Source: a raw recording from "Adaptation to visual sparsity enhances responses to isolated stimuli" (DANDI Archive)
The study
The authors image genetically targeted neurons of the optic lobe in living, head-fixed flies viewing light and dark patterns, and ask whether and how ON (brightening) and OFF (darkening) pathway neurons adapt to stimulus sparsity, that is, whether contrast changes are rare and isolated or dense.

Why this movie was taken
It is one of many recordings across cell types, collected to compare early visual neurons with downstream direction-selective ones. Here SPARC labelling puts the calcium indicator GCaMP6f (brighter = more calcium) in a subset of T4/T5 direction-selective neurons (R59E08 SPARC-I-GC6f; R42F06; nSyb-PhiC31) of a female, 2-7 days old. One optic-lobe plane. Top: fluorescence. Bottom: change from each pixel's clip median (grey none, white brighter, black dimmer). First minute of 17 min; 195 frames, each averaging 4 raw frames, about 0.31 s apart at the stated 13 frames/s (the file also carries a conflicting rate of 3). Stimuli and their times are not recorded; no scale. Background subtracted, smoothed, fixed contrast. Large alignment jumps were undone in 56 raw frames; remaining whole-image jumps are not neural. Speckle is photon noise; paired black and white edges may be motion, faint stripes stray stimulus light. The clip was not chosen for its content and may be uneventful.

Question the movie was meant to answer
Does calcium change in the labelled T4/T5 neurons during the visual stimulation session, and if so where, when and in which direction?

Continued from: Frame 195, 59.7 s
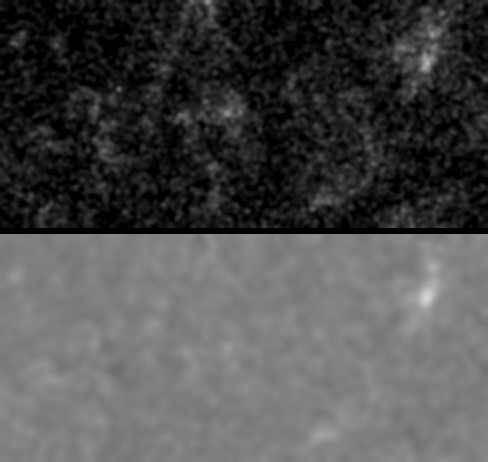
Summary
T4/T5 neurons compute motion direction by combining excitation and inhibition from neighbouring points in visual space. Depolarisation opens calcium channels, and GCaMP6f brightens until calcium is cleared. Here the labelled neurites alternate between quiet and bursts of brief, local calcium rises. Two waves at 8.0 to 10.2 and 11.1 to 13.2 s end in a curved arbor that decays over about 1.3 s. From 23.7 to 25.8 s, activity passes from one arbor to a second group of swellings and then to distant patches, mostly ending by about 27 s. From 32.6 s the curved arbor and oblique neurite return, two swellings beside the central cluster peak near 34.5 s, and a lumpy arbor at 35.1 s. The corner arbor surges at 45.5 s, the cluster at 46.5 s, a beaded neurite at 47.4 s and the corner again at 49.8 s. A last burst begins at about 57 s. Falls toward baseline in place suggest channel closure and calcium clearance.

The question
Yes, probably. The clear changes are transient increases in separate groups of neurites. I saw no convincing decrease below baseline, though dim resting GCaMP6f would hide one. Photon noise, a likely proxy for stray screen light, rises at 8 to 13, 32.3 to 37.5 and from 57 s, and falls at 22 to 27 and 46.8 to 51.7 s. The bursts accompany these ramps, except that the one at 45.2 s begins over a second before the measured fall; steady bright or dark periods are mostly silent. Another fly with the same labelling has bursts peaking near 13, 25, 34, 47 and 59 s, which supports a shared stimulus. Movement still confounds 12.3 to 13.8, 24.6, 34.2 and 35.7 s. Direction selectivity and adaptation to sparsity cannot be tested without the stimulus log.

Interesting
1. Some neurites respond during brightening (arch, lumpy arbor, oblique neurite), others mainly during darkening (first arbor, second group, beaded neurite), as T4 and T5 would. Confidence is moderate: screen light is inferred, few cycles are seen, and the corner arbor responds in both. Align the full 17 minutes to the stimulus log and test ON and OFF edges.

2. The order of recruitment runs one way at 11.1 to 13.2 and 23.7 to 25.8 s and the other way at 33.2 to 35.4 s. The curved arbor is strongest in the first and the arch in the last, as opposite preferred directions could produce. Confidence is low, with one or two passes each. Map receptive fields and tuning with moving edges, with a calcium-insensitive red marker to control for depth.

3. Tissue jumps accompany several bursts (12.3, 24.6 and 34.2 s). The fly may move in response to the stimulus; in other work active behaviour sharpens spatial tuning in Tm9, a T5 input (PMC8371135). Movement may also create part of the signal. Confidence is low, because jumps also occur in quiet periods (43.4 s). Track behaviour during volumetric two-colour imaging.

